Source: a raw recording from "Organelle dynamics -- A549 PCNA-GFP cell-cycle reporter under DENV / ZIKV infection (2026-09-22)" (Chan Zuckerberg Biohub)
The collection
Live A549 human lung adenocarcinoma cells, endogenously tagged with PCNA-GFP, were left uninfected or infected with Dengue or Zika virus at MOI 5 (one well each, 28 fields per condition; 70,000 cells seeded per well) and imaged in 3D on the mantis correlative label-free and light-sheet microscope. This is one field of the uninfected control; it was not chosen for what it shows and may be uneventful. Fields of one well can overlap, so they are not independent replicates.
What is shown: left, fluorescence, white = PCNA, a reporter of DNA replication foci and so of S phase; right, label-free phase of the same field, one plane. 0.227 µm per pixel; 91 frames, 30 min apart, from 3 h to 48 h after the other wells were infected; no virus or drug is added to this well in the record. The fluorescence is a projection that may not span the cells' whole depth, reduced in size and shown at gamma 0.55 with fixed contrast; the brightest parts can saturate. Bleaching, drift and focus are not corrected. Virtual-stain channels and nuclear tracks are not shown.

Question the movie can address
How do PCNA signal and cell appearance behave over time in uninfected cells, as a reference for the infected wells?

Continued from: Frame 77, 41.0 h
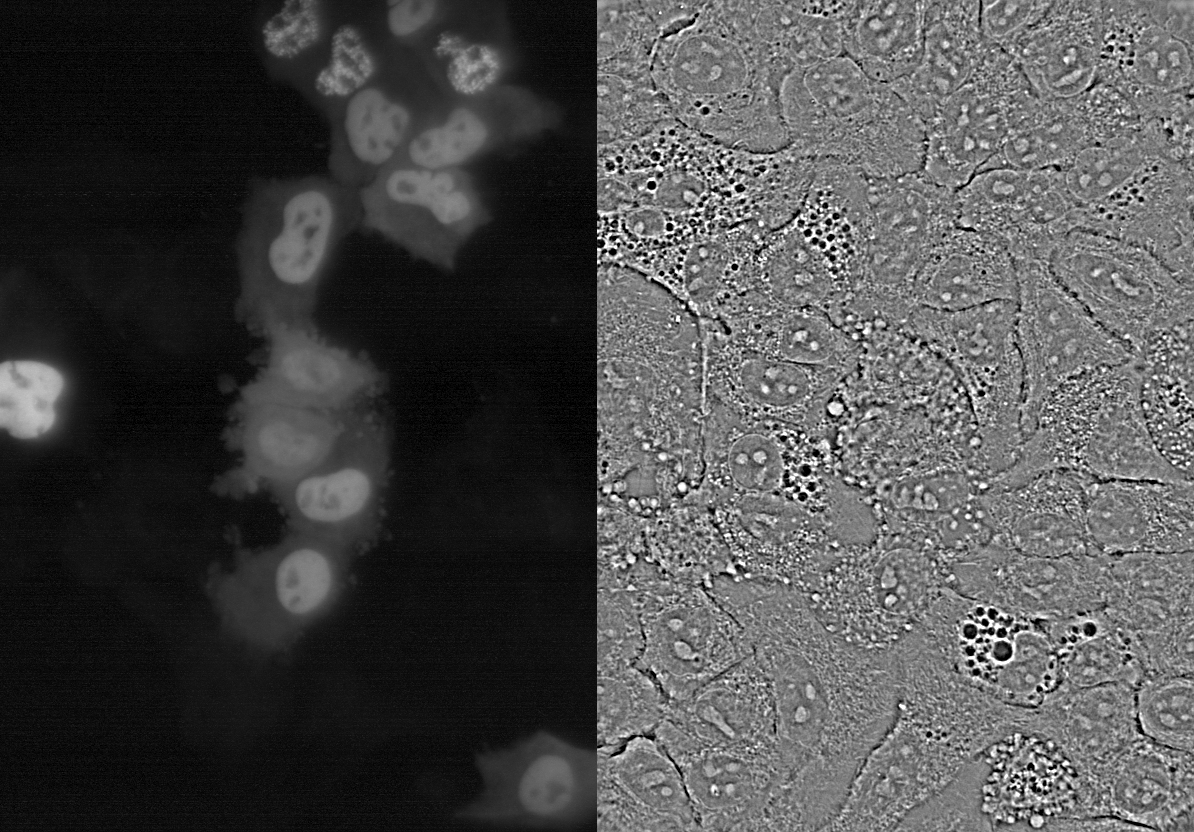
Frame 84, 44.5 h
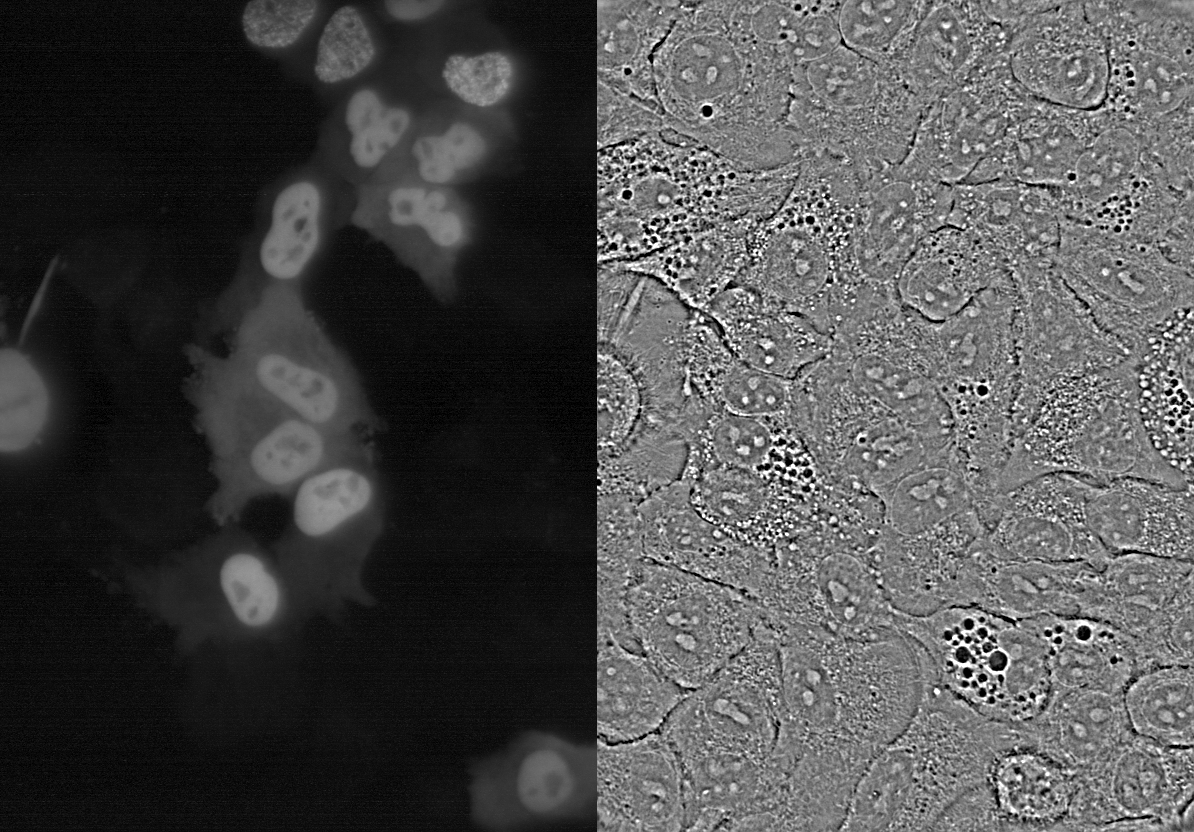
The left-edge cell enters mitosis. Its nucleus is smooth and intact through 44.0 h; by 44.5 h the cell has rounded onto retraction fibres, and PCNA is dimmer and even as envelope breakdown releases it into the cytoplasm, with a darker band that is probably the chromosome plate. Its G2 thus lasted about 3.5 h, like the other late-dividing cells, whereas those dividing before 32 h took about 1–3 h. Its full cycle was roughly 27–28 h, within the range of the other tagged cells.

The upper sister's newborn daughters flatten and regain defined nuclei by 41.5–42.0 h, yet much PCNA is still cytoplasmic at 44.5 h. Their cousins cleared theirs within about 1.5 h of dividing, so reimport pace varies even among close relatives; slower import or weaker retention are possible causes.

In the cluster, the three replicating nuclei fill with finer, denser foci, consistent with early S phase, while their lobed neighbours stay focus-free.

The blebbed lower-right cell has shrunk further without dividing or respreading, strengthening the reading that it is dying.

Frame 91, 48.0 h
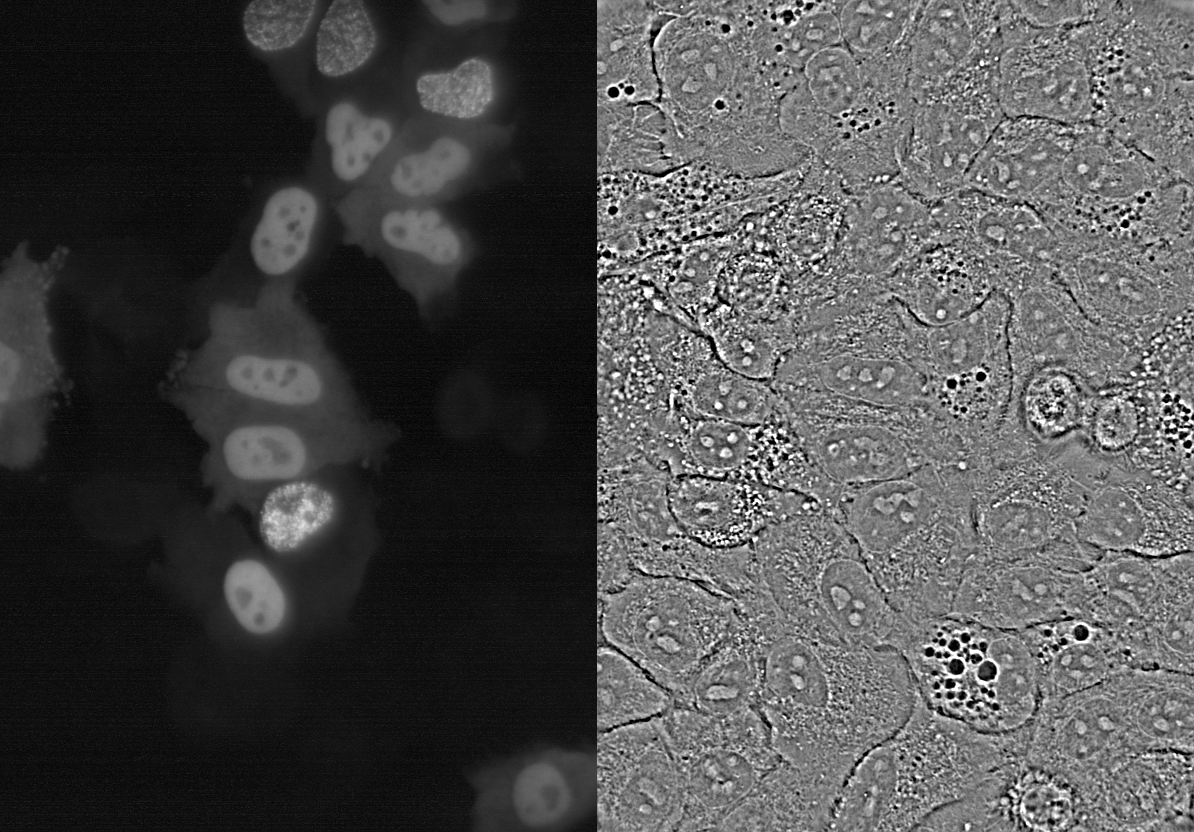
The left-edge cell completes division: by 45.0 h it is two blebbing daughters, and by 46.0 h their PCNA-containing nuclei are back, though cytoplasmic PCNA remains substantial at 48.0 h. Their parent also reimported slowly, but so did the lower-right corner cell, so the trait need not belong to one lineage.

Sisters born by 39.5 h diverge in G1 exit. One nucleus is smooth at 46.5 h but full of bright PCNA foci by 47.0 h, so origins fired and clamps loaded after a G1 of about 7.5 h; the other is still smooth. Their slow-importing cousins also remain in G1.

Three cluster nuclei continue replicating, but four neighbours stay focus-free. Two are the later-starting cell's daughters, now about 11.5 h old; two are the trio's lower cell's daughters, about 17 h old. The lower-right cell has not fired origins about 23 h after mitosis. These G1s exceed every earlier one, so some cells may be pausing or arresting; crowding is one possible cause. Untagged cells still divide, one in the left-centre by 47.0 h and another at the right by 48.0 h. The dying lower-right cell shrinks further. This uninfected baseline thus remains proliferative at 48 h, with little visible death.

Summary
PCNA clamps load onto DNA as origins fire and unload when replication ends, so the tagged nuclei act as cell-cycle clocks. At 3.0 h the four clearly visible cells were asynchronous: one was smooth (G2, as its division by 4.0 h showed), two were in earlier S and one was in late S. All divided or entered mitosis by 16.5 h. Daughters born by 17 h stayed focus-free in G1 for about 5.5–10 h, then carried foci for roughly 14.5–17.5 h. Fine foci gave way to coarse clusters, probably as replication moved to heterochromatin, and clamps then unloaded within about an hour. After a G2 of about 1–4.5 h, envelope breakdown diluted PCNA through the rounded cell, and blebbing daughters rebuilt their nuclei. Cycles tracked from birth took about 24–31 h. By 48.0 h three cluster nuclei and one newer daughter were in S, while others remained in G1, two of them for about 17 h and the lower-right corner cell for about 23 h. Untagged cells divided throughout, and division and spreading closed the gaps. One blebbed lower-right cell was probably dying.

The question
The movie answers this partly. It gives a clear sequence for uninfected cells: diffuse G1 PCNA (lower daughter, 11.5 h), replication foci (25.5 h), bright smooth G2 nuclei (37.0 h), then cytoplasmic dilution at mitosis and dimmer G1 nuclei. Phase shows rounding, blebbing and respreading at normal divisions, so these features alone would not indicate viral damage. Vesicles and droplet-like bodies also occur without infection. Cytoplasmic PCNA likewise persists for hours after some divisions. Long G1 is also part of this baseline, so fewer S-phase cells late in an infected well would not by itself show a viral block. The limits are real: only a few related lineages carry visible tag, most nuclei cannot be staged, and this is one field. Brightness is uncorrected for bleaching or focus, and no infected well is shown.

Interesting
1. S phase lasted about 14.5–17.5 h in cells timed from entry, against 6.8 h measured in HCT-116 cells (PMC5522303). Gap phases also lengthened: G2 took about 1–3 h in cells dividing before 32 h and 3.5–4.5 h later, and G1 rose from 5.5–10 h to 17–23 h without S entry in some cells. A second uninfected field also shows lobed nuclei staying focus-free for over a day. Light exposure, tagged PCNA or crowding could contribute. Retained PCNA does not rule out arrest, since contact inhibition did not lower it in HeLa cells (PMC5464964). I am fairly sure of the durations, unsure of the cause. Test with EdU pulses in unimaged, untagged cells, varying light dose and density.

2. PCNA returned slowly to nuclei in the left-edge cell, its daughters, one sister's daughters and the lower-right cell. The left-edge cell still entered S, whereas the lower-right cell had not by 48.0 h. Slow return also occurs in other uninfected fields, so it need not be inherited in one lineage; weaker import or retention are possible. Confidence is moderate, because cell thickness affects a projection. Test with 3D nuclear-to-cytoplasmic ratios and an unrelated import reporter.

3. Some untagged cells became packed with droplet-like bodies; one shared them unequally between its daughters at 39.0 h, and another appears multinucleate at 25.5 h. Droplets could mark metabolic stress or failed cytokinesis, and would confound flavivirus comparisons, since these viruses use host lipids. Their identity is a guess; test with BODIPY, membrane and DNA stains.

